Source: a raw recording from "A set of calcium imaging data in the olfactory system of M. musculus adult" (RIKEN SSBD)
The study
Two-photon GCaMP imaging in the adult mouse olfactory system (sensory neuron cell bodies, their axon terminals in glomeruli, and mitral/tufted cells), comparing activity during nasal airflow and during odors at several dilutions. Narrow strips are scanned at about 28 Hz to follow single sniff cycles.

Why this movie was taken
It is one recording of a series with odor at different dilutions. A living, tracheotomized mouse expressing GCaMP3 (brighter when calcium rises) receives valeraldehyde 1:100 for 12 s under artificial sniffing, one cycle per 0.6 s (odor, dilution and sniffing inferred). The signal is from mitral/tufted cells, probably their dendrites in glomeruli (inferred). Both panels show the same 306 x 24 µm strip, 0.66 µm per displayed pixel. Top: fluorescence, lightly smoothed. Bottom: dF/F against the mean of 48-53 s, 4 µm blur: black no change; red, yellow, white increasing; blue, cyan decreasing. The 288 frames, 0.097 s apart, each average 3 scans and cover 48.0-75.9 s of an 81 s recording. Odor onset, about 55 s, is inferred, not recorded; there is no breathing trace. Motion and bleaching are uncorrected; detector offset is not subtracted.

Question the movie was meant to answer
Does mitral/tufted fluorescence in this strip change around the odor period, and if so where, when and in which direction?

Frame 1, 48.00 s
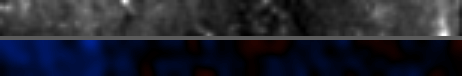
Mitral and tufted cells are the output neurons of the olfactory bulb. Each typically sends one apical dendrite into a single glomerulus, where axons of sensory neurons sharing one odorant receptor release glutamate onto its tuft. Spikes and synaptic input open calcium channels and NMDA receptors, so GCaMP3 brightens, with a lag of tens to hundreds of milliseconds. Periglomerular and granule cells inhibit these neurons, so an odor can raise or lower their calcium. Airflow alone can also drive them, because many sensory neurons respond to mechanical stimulation as well as odorants. Valeraldehyde, an aldehyde that usually recruits dorsal glomeruli, will test how odor adds to this airflow rhythm.

The cells are now in the presumed pre-odor state, with airflow probably continuing. GCaMP3 fills diffuse, fine-textured neuropil, probably dendritic tufts, flanking a dimmer zone with small bright profiles that may be a gap between glomeruli. A bright, elongated process near one end could be a thicker dendrite. The neuropil at the opposite end lies modestly below its own 48-53 s mean, while the rest stays near baseline. This regional dip is probably the trough of a sniff-locked or spontaneous fluctuation, but one frame cannot separate that from slow drift or slight tissue movement.

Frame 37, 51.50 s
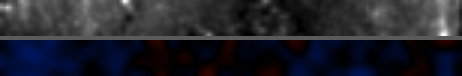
The mitral/tufted dendrites stay in their presumed pre-odor state, but the neuropil opposite the bright process already follows a steady rhythm. Its calcium swings roughly 5-10% above and below the 48-53 s mean, with six peaks from 48.29 to 51.21 s, one about every 0.6 s. This matches the inferred artificial sniff, so airflow alone probably drives this glomerulus: in other work, nasal airflow without added odor made some rat mitral/tufted cells fire in time with respiration (PMC3027679). The low calcium at 48.00 and 51.50 s is therefore a trough of this cycle, not a lasting deficit.

The neuropil beside the bright process and the middle neuropil change far less, with fluctuations of only a few percent, so their receptors or circuits seem much less sensitive to airflow. The middle's faint brightening around 49.75-50.33 s is too weak to count as a response. The sharp border where the strong rhythm stops may separate glomeruli receiving different receptor input. Fine structures keep their positions, which makes large tissue movement an unlikely cause of the rhythm.

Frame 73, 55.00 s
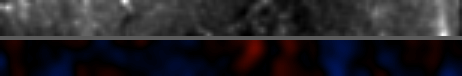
The mitral/tufted dendrites show no clear odor response by 55.00 s; the neuropil opposite the bright process simply continues its airflow rhythm. Its calcium keeps rising and falling about every 0.6 s, within about 10% of its mean on either side, with peaks at 54.22 and 54.80 s and troughs between. Its average does not drift away from baseline, so a slow late-baseline rise is excluded. A quiet moment at 55.00 s is expected if valeraldehyde is only now entering the nose, since odor transport, receptor transduction and GCaMP3's own rise each add delay.

Averaged over the whole pre-odor period, the other two territories carry a trace of the same rhythm, only about 1% either way: the neuropil beside the bright process nearly in step with the opposite flank, and the middle roughly half a cycle away. Each glomerulus may thus have its own weak phase preference for airflow, before any odor arrives.

The small profiles in the dim zone show weak, patchy increases at 54.42-55.00 s. With so little resting fluorescence there, noise or slight displacement could produce them, so they are not convincing activation.

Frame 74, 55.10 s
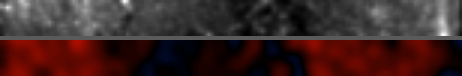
Calcium rises abruptly in mitral/tufted dendrites on both sides of the strip, within about 0.1 s. The neuropil opposite the bright process goes from its mean to about 14% above it, and the neuropil beside that process from slightly below to about 11% above. The dendrites between them stay near baseline, so the two flanks probably belong to separate glomeruli receiving nearly synchronous sensory input, while the middle receives little so far or is held back by inhibition.

This is probably valeraldehyde's first effect rather than another airflow cycle. Before it, the flank beside the bright process had never exceeded its mean by more than about 2-3%, and the opposite flank by more than about 10%. The odor seems to arrive with the incoming sniff, since the flank's last airflow peak was at 54.80 s. Continued growth or persistence beyond one sniff would confirm it. Bright structures hold their positions along the strip, making lateral movement an unlikely cause, although a small shift in depth remains possible. The dim zone's patches rearrange without strengthening, supporting noise or displacement there.

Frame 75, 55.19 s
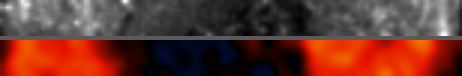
Mitral/tufted dendrites in both flanking neuropils are now strongly excited: within another 0.1 s their calcium climbs from a modest to a large increase, about 36% above baseline in each, and the resting fluorescence itself visibly brightens. This favors valeraldehyde over an ordinary airflow cycle. Airflow alone moved the flank beside the bright process by only a few percent and the opposite flank by up to about 10%. Whether the drive lasts needs more than one cycle.

The increase fills each flank and stops at its inner border, most sharply beside the bright process, as expected if sensory axons drive whole tufts within separate glomeruli whose receptors both bind this aldehyde. The neuropil between stays slightly below baseline without deepening, so there is still no clear inhibition. Such spatial selectivity argues against a general depth shift. The bright process shows a smaller fractional rise, perhaps because its resting fluorescence is high or it belongs to another cell.

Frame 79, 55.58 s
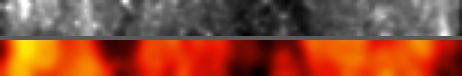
The neuropil between the two flanks now joins the response: its mitral/tufted dendrites lose their slight deficit by 55.39 s, rise weakly by 55.49 s and strongly by 55.58 s. This corrects the earlier suggestion that the middle receives little input; it is driven, but about 0.3-0.4 s after the flanks, more than half the inferred sniff. Its receptors may bind valeraldehyde less tightly, so sensory neurons fire later, or early inhibition may delay its output cells; calcium alone cannot separate these. A narrow, weakly changing band separates it from the flank opposite the bright process, supporting a distinct glomerulus.

The flanks also diverge. Calcium beside the bright process peaks around 55.29-55.39 s and is already falling, whereas the opposite flank peaks near 55.49 s and stays high. Such staggered timing argues against a shared depth shift. The signal has not yet outlasted one sniff, so persistence remains untested.

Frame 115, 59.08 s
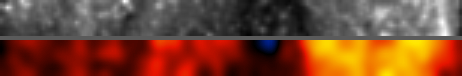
Mitral/tufted dendrites now respond to each sniff of valeraldehyde with a fresh burst on top of raised calcium, and the drive has outlasted about six sniffs, so one strong airflow cycle no longer explains it. All three territories pulse about every 0.6 s. The flanks pulse nearly together, while the middle peaks about half a cycle later, repeating at every sniff the lag it showed at onset.

The territories also diverge. Dendrites beside the bright process respond most strongly: their peaks reach about 87% above baseline at 56.55 s and still 72% near 59.0 s, with lows between sniffs of roughly 45-55%. The middle peaks near 57% at 56.17 s, then in weaker bursts. The flank opposite the bright process peaks near 70% at 55.87 s, but successive peaks shrink to about 26% by 58.9 s. Since a neighbour stays high, loss of odor or uniform bleaching cannot explain this fading. Receptor-specific adaptation, presynaptic inhibition of sensory terminals or growing inhibition of the output cells could.

A small patch at the inner edge of the fading flank builds up later, its pulses strongest around 58.30 s. It pulses in time with that flank, so a slowly recruited dendrite fits better than displacement. The dim zone returns to about its resting level, without convincing inhibition.

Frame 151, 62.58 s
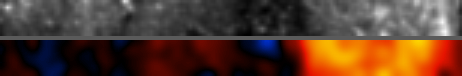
The mitral/tufted territories adapt to presumed continuing valeraldehyde at different rates, while each keeps its sniff rhythm. Dendrites beside the bright process still receive a strong burst every 0.6 s, their peaks easing from about 67% to 56% above baseline. The middle keeps bursting about half a cycle later, with peaks declining from about 30% to 22%; it looks weak at 62.58 s because that moment falls in its trough. The flank opposite the bright process still pulses with its neighbour, but its peaks shrink from about 19% to 2%, and its cycle average reaches baseline by about 61.5 s, with lows about 9% below.

The sustained neighbours argue against odor loss. The fading flank probably loses sensory drive through adaptation or presynaptic inhibition, or its output cells become inhibited. In other mice, glutamate release onto these dendrites itself adapted strongly in some glomeruli at higher odor concentrations (PMC8059884), so the loss could lie in the input. The below-baseline lows alone do not show suppression, because this flank also dipped below its mean before odor.

The dim zone's small decrease stays in place throughout, so random flicker does not explain it. Local inhibition or a slight lasting displacement of a small profile could, and low resting fluorescence would exaggerate either.

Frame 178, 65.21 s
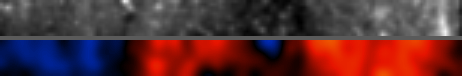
The mitral/tufted territories continue to fire at different phases of each sniff. Dendrites beside the bright process peak about every 0.6 s at roughly 50-55% above baseline and fall to about 30% between sniffs. The opposite flank rises and falls nearly with them, but between its mean and about 10% below it. The middle does the reverse: its smaller bursts, roughly 13-20% at their peaks, come about 0.3 s after the flanks' peaks, and its highest value here, at 65.21 s, is one of these peaks rather than lasting growth. Slower sensory recruitment or early inhibition in each cycle could produce that steady lag.

The opposite flank's rhythm is nearly as large as before odor, yet its whole cycle now sits about 5% lower, so its peaks only just reach the baseline mean. That is a small net decrease rather than merely the return of pre-odor troughs. Weaker sensory drive or inhibition could cause it, and it is too small to exclude slow local drift. Opposing changes in adjoining territories argue against a uniform depth shift or bleaching.

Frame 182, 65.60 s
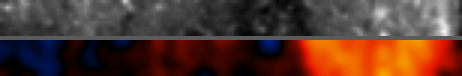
Two glomerular territories swing up together while the one between them swings down, as in the preceding sniffs. Mitral/tufted dendrites in both flanks reach a low near 65.30 s, then gain calcium by 65.40 s. Those beside the bright process peak around 65.50 s and largely hold to 65.60 s; the opposite flank recovers only from below its mean to near baseline. The middle falls throughout this upswing, from about 20% above baseline to 7%, so its 65.21 s increase was one burst in its cycle. The middle's lag is probably caused by later sensory input or early inhibition.

The flank beside the bright process stays well elevated even at its low, so sustained drive, or calcium and GCaMP3 decaying too slowly between sniffs, underlies its rhythm. The opposite flank keeps a rhythm without net excitation, perhaps mainly airflow-driven. Its peaks, however, come about 0.1 s earlier in the sniff than before odor, so valeraldehyde may still shape its timing. The dim zone's decrease ignores the swing, favoring a lasting displacement or steady local change over sniff-locked inhibition.

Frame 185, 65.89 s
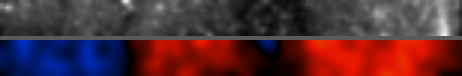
The territories now swing back the other way, completing another cycle of alternating output. In both flanks, mitral/tufted dendrites lose calcium from 65.60 to 65.89 s: those beside the bright process fall steadily but stay well elevated, and the opposite flank sinks from near its mean to below it throughout. The middle rises from weak to moderate, mostly after 65.69 s, so its trough was temporary.

The flanks' lows near 65.30 s and again at 65.89 s keep the 0.6 s rhythm present since before odor. The flanks' fall is slower than their rise, as expected when a brief burst of sensory input is followed by calcium clearance and slow GCaMP3 decay.

Later sensory input could explain the middle's lag. Inhibition between glomeruli could also sharpen the alternation. The opposite flank's low, about 12% below its mean, is only slightly deeper than its pre-odor troughs, but its peaks no longer rise above the mean as they then did. Its average is therefore mildly lowered, from less drive or more inhibition, without showing which.

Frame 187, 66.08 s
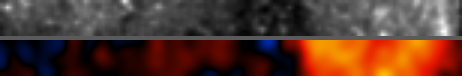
A new sniff cycle appears to begin, with both flanking territories recruited again while the middle's output wanes. Mitral/tufted dendrites beside the bright process gain calcium at each step from 65.89 s, going from well elevated to strongly elevated by 66.08 s. The opposite flank starts recovering by 65.98 s and is a patchy mix around its mean by 66.08 s. The middle sinks from moderate to weak over the same time.

The flanks' lows at about 65.30 and 65.89 s, each followed by a joint upswing, strengthen the fit to a 0.6 s sniff. About 11 s after the inferred odor onset, sensory input beside the bright process has therefore not adapted away, and each sniff probably adds a fresh burst to its raised calcium. The opposite flank again stops near baseline, so its rhythm still shows no net odor excitation.

The middle's fall could be clearance of calcium from its own later burst, so inhibition from its neighbours is not required. The dim zone's decrease again stays put, arguing against sniff-locked inhibition there.

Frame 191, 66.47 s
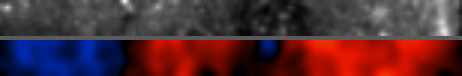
The alternation repeats: both flanking territories pass their peak and lose calcium while the middle is recruited again. Mitral/tufted dendrites beside the bright process hold strongly elevated to 66.18 s, then fall to a lower but still clear elevation by 66.47 s. The opposite flank goes from patchy, near its mean, to uniformly below it. The middle stays weak through 66.18 s, begins rising at 66.28 s and is moderately elevated by 66.37-66.47 s.

Flank lows near 65.30, 65.89 and now about 66.47 s space at nearly 0.6 s, so sniff-locking is firmer, although this last low may not be complete. The middle starts up about 0.3 s after the flanks did, close to its lag at odor onset. A lag preserved for 11 s probably reflects fixed differences in sensory timing or fast inhibition within each sniff, not slowly building suppression.

Opposite changes across a stationary border between the middle and the falling flank support separate glomeruli and oppose tissue motion.

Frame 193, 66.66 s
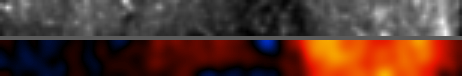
A third sniff-locked upswing drives both flanking territories. Mitral/tufted dendrites beside the bright process climb from clearly to strongly elevated, with the larger step after 66.57 s, and their increase fills the territory up to its inner border. The opposite flank loses most of its deficit and reaches a patchy mix around its mean. The low at 66.47 s was therefore the end of the flanks' decline, and three lows about 0.58-0.59 s apart match the inferred 0.6 s sniff within the sampling interval.

The middle weakens at each step, from moderate to weak, as the flanks rise. Inhibition recruited by the flanks could cut its output short, but in a steady rhythm a later burst that simply clears would show the same coincidence.

Sensory drive beside the bright process still renews strongly about 11.6 s after inferred onset, so odor has probably not yet ended. The dim zone's decrease persists; new weak deficits along one edge there are not convincing, given its low resting fluorescence.

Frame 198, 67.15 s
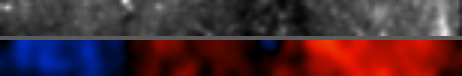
The flanking territories finish another sniff-locked cycle, and the middle answers with a small burst at its usual delay. Mitral/tufted dendrites beside the bright process hold near their peak to 66.76 s, then lose calcium steadily to a lower but still clear elevation by 67.05-67.15 s. The opposite flank just reaches its mean at 66.76 s, then sinks below it throughout, lowest at 67.15 s. The middle's gain around 66.96-67.05 s reaches about 13% above baseline and is fading by 67.15 s. The two preceding bursts reached about 17-18%, but several bursts since 63 s were as small as this one.

Ordinary cycle-to-cycle variation therefore suffices, and the small burst is not by itself a sign that odor drive is ending. It still follows the flanks' peak by about 0.3 s, so the middle was probably driven by the same sniff of valeraldehyde. It also shows that the strength of the middle's burst need not track the flanks' strength, which weakens the idea that inhibition from active flanks alone cuts the middle's output. The flanks' next upswing is not yet visible, but it is at most slightly late, so odor offset remains unproven.

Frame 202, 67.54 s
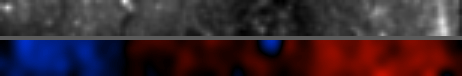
Sensory drive to the mitral/tufted dendrites beside the bright process now appears to lapse. Their preceding lows predict an upswing after about 67.05 s, but calcium instead falls almost continuously, from about 26% above baseline at 67.15 s to 15% by 67.54 s. This missed burst is the first strong sign that valeraldehyde has ended, about 12 s after inferred onset. The elevation that remains probably reflects calcium clearance and slow GCaMP3 decay, perhaps with some lingering odor or network activity.

The opposite flank stays below its mean, but it does make a small upswing of about 4% near 67.35-67.44 s, roughly one sniff after its last peak, before sinking again. One upswing this weak is only suggestive, yet its timing fits airflow continuing without odor. A pause in sniffing remains possible; clear rhythm there while its neighbour keeps decaying would favor odor offset alone. The middle fades from about 9% to 4% without a new burst, consistent with losing odor drive on the same sniff as its neighbour. The dim zone's local decrease persists, again independent of these responses.

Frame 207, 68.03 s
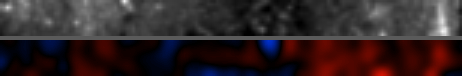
Mitral/tufted dendrites opposite the bright process recover while the odor-responsive territories gain nothing, which favors valeraldehyde ending with airflow still driving this flank. The flank stays well below its mean through 67.73 s, begins recovering by 67.83 s, and by 68.03 s is patchy around its mean. This rise of about 14% is as large as its pre-odor airflow swings, and it comes about 0.6 s after the faint upswing near 67.44 s, as continuing sniffs predict. The weakness of that earlier upswing leaves a brief airflow disturbance possible. Slow release from inhibition could also lift the flank; a prompt fall would favor a sniff.

Beside the bright process, calcium falls from about 15% to 10% above baseline by 67.73 s, then stays near that weak level, without the strong burst each sniff brought earlier. Residual odor or weak airflow input may be slowing its decay. The middle loses its weak elevation and becomes a mix around baseline, consistent with calcium clearing without new drive; its small deficits do not establish inhibition. The dim zone's decrease persists.

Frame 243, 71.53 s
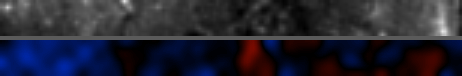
The odor response has now ended, while the flank opposite the bright process passes through a slow rebound. Mitral/tufted dendrites beside the bright process fall from about 9% above baseline to 3% by 68.61 s and lie around baseline from about 69 s, without any burst between, so the decline probably reflects calcium clearance and GCaMP3 decay after valeraldehyde ended.

The opposite flank did not make the large sniff cycles seen earlier. After small ripples around its mean to about 69.0 s, it holds a plateau roughly 3-6% above it from about 69.2 to 70.6 s, then declines smoothly, crossing its mean near 70.75 s and reaching about 10% below it by 71.53 s. Its sniff rhythm is only about a fifth as large as before odor. A slow rise and fall lasting several sniffs points to recovery from adaptation or inhibition followed by a new loss of drive, rather than to single airflow cycles; the movie does not show which cells cause it. Its neighbour's flat baseline opposes uniform bleaching or a shared shift.

The middle hovers near baseline, ending slightly below it, too weakly to show suppression. The dim zone's decrease now borders a stronger local increase, which favors slight displacement of its small profiles over inhibition.

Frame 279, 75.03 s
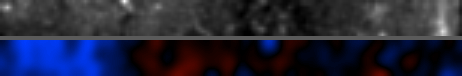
Mitral/tufted dendrites opposite the bright process sink further below their 48-53 s mean, while the other two territories stay close to baseline. The deficit deepens from about 10% at 71.53 s to 17% at 72.69 s and then holds near 16-20% through 75.03 s, filling the territory and fading towards its inner border. This is about twice the depth of pre-odor troughs, and calcium stays low continuously: the airflow rhythm that once moved this flank by about 6-7% either way has shrunk to around 1%.

Airflow itself probably continues. The dendrites beside the bright process and the middle keep a faint 0.6 s rhythm, about 1% either way, as before odor, with the middle again roughly half a cycle apart. The opposite flank has therefore probably lost its airflow response selectively, through reduced sensory drive or post-odor inhibition of its terminals or output cells. In other mice, calcium decreases in these cells nearly always came with reduced glutamate input (PMC8059884), which makes the input a good suspect here.

Stable neighbours oppose uniform bleaching. Beside the bright process, calcium shows no renewed strong burst, supporting a finished odor response. The increase bordering the dim zone's persistent decrease fades, so it was not lasting activation.

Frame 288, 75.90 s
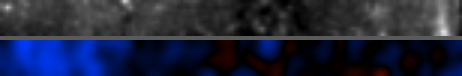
Mitral/tufted dendrites opposite the bright process stay at low calcium without a clear sniff-driven upswing. Their deficit fills the territory through 75.90 s at about 16-21% below the mean, easing only slightly around 75.22 s. This interval exceeds one 0.6 s sniff, so a cycle of pre-odor size would have shown.

The 48-53 s mean includes airflow-driven peaks, so losing that drive would leave calcium below it. A general stop of airflow is unlikely, because the neighbours' faint rhythm had persisted during the preceding seconds. More probably this glomerulus alone has stopped following airflow, because its sensory neurons have adapted or because inhibition holds their terminals or the output cells down; these cannot be separated here. Random local drift is also unlikely, since three other trials of the same stimulus end with a similar deficit.

The middle loses its weak increase by 75.32 s and does not regain it one sniff later; at this size a single cycle neither supports nor refutes its airflow rhythm. Dendrites beside the bright process stay within about 3% of baseline, confirming that their strong odor response is over. The dim zone's fixed decrease, partly ringed by a weak increase, still favors slight displacement.

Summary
Mitral and tufted cells carry odor signals out of the olfactory bulb; sensory axons excite their dendritic tufts in glomeruli, and GCaMP3 reports the resulting calcium. Three territories, probably separate glomeruli, behaved differently. Before odor, the flank opposite the bright process swung roughly 6-7% either way every 0.6 s, probably with airflow; the others moved about 1%. From 55.10 s both flanks rose abruptly, followed by the middle about 0.3 s later. All three then pulsed with each sniff, the flanks together and the middle about half a cycle later. Dendrites beside the bright process were strongest, with peaks near 87% at 56.55 s and 48% at 66.76 s. The middle continued in weaker bursts. The opposite flank peaked near 70%, but its cycle average faded to baseline by about 61.5 s. The burst beside the bright process was missing after 67.1 s and its calcium neared baseline by about 69 s, fitting odor offset. The opposite flank rebounded slightly at 69-70.6 s, then sank to about 19% below its mean and nearly lost its rhythm.

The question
The movie answers clearly that fluorescence changes, and where, when and in which direction; it answers only partly why. All three territories increase: the flanks from 55.10 s, the middle by 55.49-55.58 s. The increase beside the bright process lasts about 12 s (compare 48.00, 55.58, 65.89 and 67.15 s) and is gone by 75.90 s. The opposite flank reverses from a strong increase at 55.58 s to a deficit at 75.90 s. During late odor its cycle average was only about 5% low, but its final deficit is about twice as deep as pre-odor troughs. Three other trials repeat the onset, the lag, the fading and the final deficit, so random drift is unlikely; territory-specific timing opposes shared motion or bleaching. Attribution to valeraldehyde rests on inferred timing, without a blank or breathing trace. Unsubtracted offset makes amplitudes across territories hard to compare.

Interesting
First, the middle lagged the flanks by about 0.3 s in every sniff, and odor moved the opposite flank's peaks about 0.1 s earlier than under airflow alone. Both features recur in the other trials. Sniff phase might help encode odor identity, through sensory timing or fast inhibition. I am fairly sure of the timing, unsure of its cause. Recording airflow while imaging sensory terminals and output dendrites, with and without GABA receptor blockers, would test it.

Second, the opposite flank faded within about 6 s while its neighbour, similarly strong in the first sniff, persisted. This suggests glomerulus-specific adaptation or inhibition. In other mice, glutamate input to these cells adapted strongly in some glomeruli at higher concentrations (PMC8059884). Dilution series, terminal imaging and GABA-B antagonists could separate sensory adaptation, presynaptic inhibition and inhibition of output cells.

Third, after odor the opposite flank lost its airflow rhythm while its neighbours kept their faint 0.6 s rhythm, so airflow probably continued. I am fairly confident of the selective loss, not of its mechanism: sensory adaptation or lingering inhibition could cause it. Longer recordings with clean-air and no-airflow trials, and imaging of the sensory terminals, would discriminate.

